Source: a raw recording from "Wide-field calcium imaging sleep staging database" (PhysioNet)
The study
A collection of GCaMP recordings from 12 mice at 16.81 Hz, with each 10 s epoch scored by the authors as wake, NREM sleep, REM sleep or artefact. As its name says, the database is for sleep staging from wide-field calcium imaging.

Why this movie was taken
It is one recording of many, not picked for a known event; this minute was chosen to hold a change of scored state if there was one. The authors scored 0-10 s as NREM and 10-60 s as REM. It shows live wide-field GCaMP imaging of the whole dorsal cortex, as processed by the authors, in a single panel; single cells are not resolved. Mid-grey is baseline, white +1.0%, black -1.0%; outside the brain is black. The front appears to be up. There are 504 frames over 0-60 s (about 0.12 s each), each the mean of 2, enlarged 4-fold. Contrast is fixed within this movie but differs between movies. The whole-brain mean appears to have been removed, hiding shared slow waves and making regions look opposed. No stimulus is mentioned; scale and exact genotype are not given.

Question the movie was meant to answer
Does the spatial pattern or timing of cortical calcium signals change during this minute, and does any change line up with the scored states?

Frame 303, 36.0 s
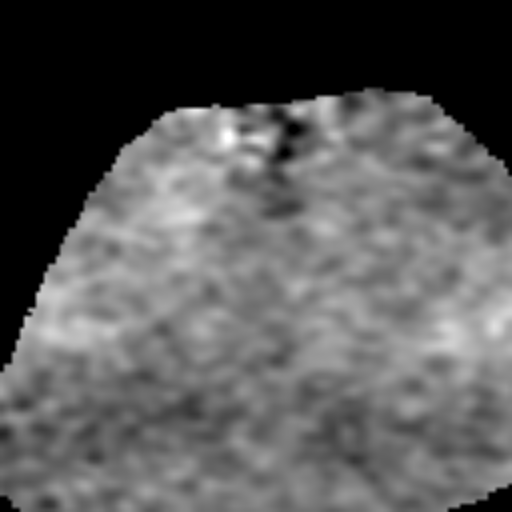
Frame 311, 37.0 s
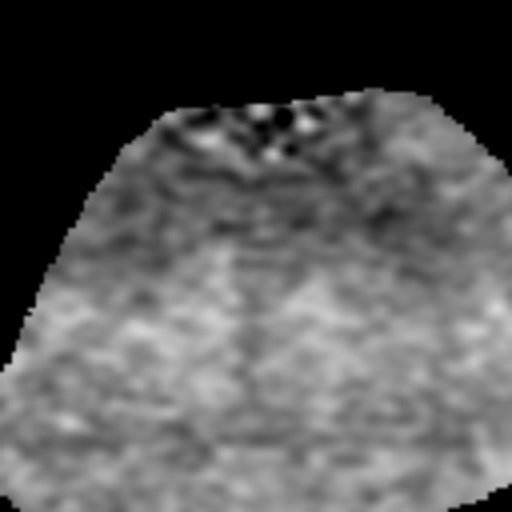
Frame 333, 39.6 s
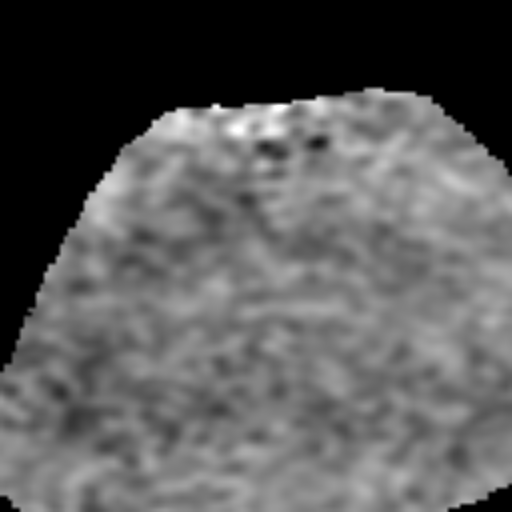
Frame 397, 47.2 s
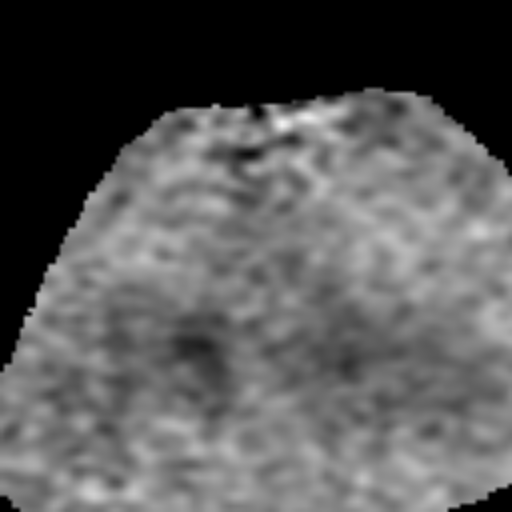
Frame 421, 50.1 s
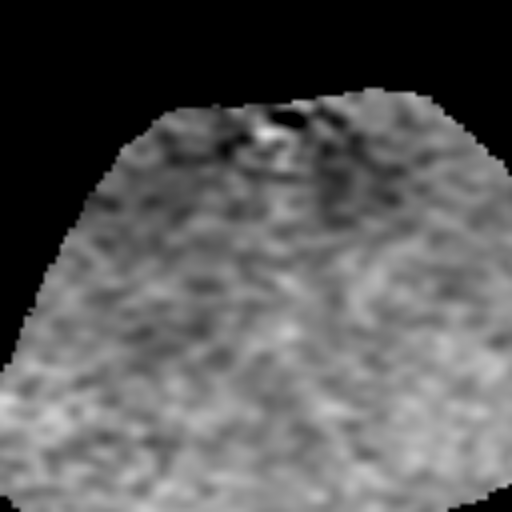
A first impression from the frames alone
Both posterior-led REM episodes start laterally and shift toward the midline over several seconds. Seen: at 30.8 s paired activity sits in posterolateral cortex, and by 34.1 s it flanks the midline. About 20 s later the order recurs: raised posterolateral cortex at 50.1 s, compact paramedian foci at 53.0 s, foci closer to the midline at 54.6 s and raised medial parietal cortex at 56.4 s. The notes describe each stage but not the shared order. Inference: a slow handover from lateral sensory or visual populations to the medial visual-retrosplenial network, far slower than a slow wave, perhaps a repeated REM sequence. Successive firing of fixed areas would look the same as drift, and two examples could be chance.

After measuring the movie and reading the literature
Side-to-middle REM order: two bouts, one mouse
In one minute of one mouse's REM sleep, both of two bouts of activity at the back of the cortex peaked at the sides before the middle by about 3 seconds, but only one showed a gradual inward shift, and the single clear REM bout found in another mouse spread outward instead.

The decisive tests are missing: many REM bouts per mouse, data with the whole-brain mean retained, and alignment to eye movements or pontine waves. What can be said rests on two bouts in one mouse and one bout in another.

During REM sleep the back of the mouse cortex becomes strongly active. The first reader saw two bouts begin laterally and shift to the midline, and proposed a repeated handover from lateral visual to medial retrosplenial networks.

The order of peaks is there in 2 of 2 bouts, with lags of about 3.0 and 2.6 s. The first bout also shows a graded inward onset in both hemispheres, from 29.9 s at the lateral edge to 31.8 s beside the midline. The lateral site on the right stays active while a more anterior medial site joins it, which looks like recruitment rather than a gliding patch.

The second bout starts almost everywhere together, then lateral cortex reaches 70% of its small rise about 2 s before medial cortex does. Its paired foci stay 15-20 pixels from the midline from 51.5 to 55.5 s and do not approach it. The first bout's medial site is nearly silent in the second until 56 s. An order recurs; a route does not.

The evidence for that order is mixed. Only 0.9% of surrogates give lags of at least 2.5 s throughout, a limit chosen afterwards, but 15% give lateral-first throughout. The lead depends on region choice (p 0.01-0.35) and is not significant for 42-60 s alone. Lateral minus medial falls in both bouts, so uniform mean removal did not make the relative order, but a hidden shared signal could shrink the peak lags to zero.

REM-specificity is not shown: the NREM epoch has the same sign and 4 of 6 awake events in this mouse were lateral-first. Of three other REM movies, one had a clear surge, and it ran outward from the midline: half-rise 51.0 s medially to 53.5 s laterally. Its peak order is not clean and its asymmetry is not significant (p 0.56), so it shows that the order is not universal, not that outward is the rule.

The nearest opened paper, PMC9653484, reports REM posterior activity often spreading from retrosplenial cortex. What would be new is the reverse order. The record is silent and its paper was not found.

I infer that fixed posterior areas switch on in varying order. A true lateral-to-medial sequence in some bouts or some mice remains possible, at about 20%.

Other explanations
(1) A genuine, perhaps mouse-specific, lateral-to-medial REM sequence, about 20%. For: 2 of 2 bouts in Ms1, 0.9% surrogate rate. Against: different medial sites, 42-60 s alone not significant, Ms6 surge opposite.
(2) A state-independent lateral lead in Ms1 (network, window or vascular), about 10%. For: 4 of 6 awake events lateral-first and same sign in the NREM epoch. Against: awake asymmetry p=0.41.
(3) Residual haemodynamics, or non-uniform mean regression, about 6%. For: REM has large blood-volume changes (PMC7758068, abstract in search); no uncorrected trace is available. Against: paired focal sites, not vessel shapes. Uniform mean removal is excluded for the relative order but not for the size of peak lags.
(4) Motion or vessel artefact, about 2%: speckle lies at the frontal midline, away from these sites.

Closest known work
PMC9653484 (opened, passages read; figures not seen): wide-field GCaMP6s in sleeping mice; occipital cortex including retrosplenial and visual areas dominates REM, and activity 'often occurred as a spreading activation pattern starting from the RSP' (Fig. 4c, Supp. Fig. 13, Supp. Movies 4-5 per the text). Same: posterior-led REM surges that spread; Ms6 matches the direction. Left as new: lateral peaks preceding medial ones in 2 of 2 bouts of one mouse; I saw no lateral-first sequence in the passages read. 
PMC8219679 (not opened): hippocampus-retrosplenial interaction in phasic REM by electrophysiology, no cortical map. 
PMC5401891 (not opened): slow-wave motifs by voltage imaging in anaesthesia; different state. 
PMC7758068 (not opened): large REM blood-volume changes, relevant to rival 3.

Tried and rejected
Tracking the brightest spot as a moving patch: it jumps between fixed sites and does not glide in episode 2. Circular-shift null (p~0.00) replaced by phase randomisation and an ROI sweep. SVD of each episode (first two modes 82% and 81% of variance) does not distinguish drift from fixed areas. My earlier statement that episode 2 was near-simultaneous was too strong: it holds at onset but not at 70% rise. Many more REM bouts, mean-retained data and eye or pontine signals were needed and could not be tested; the movie limit was used up.

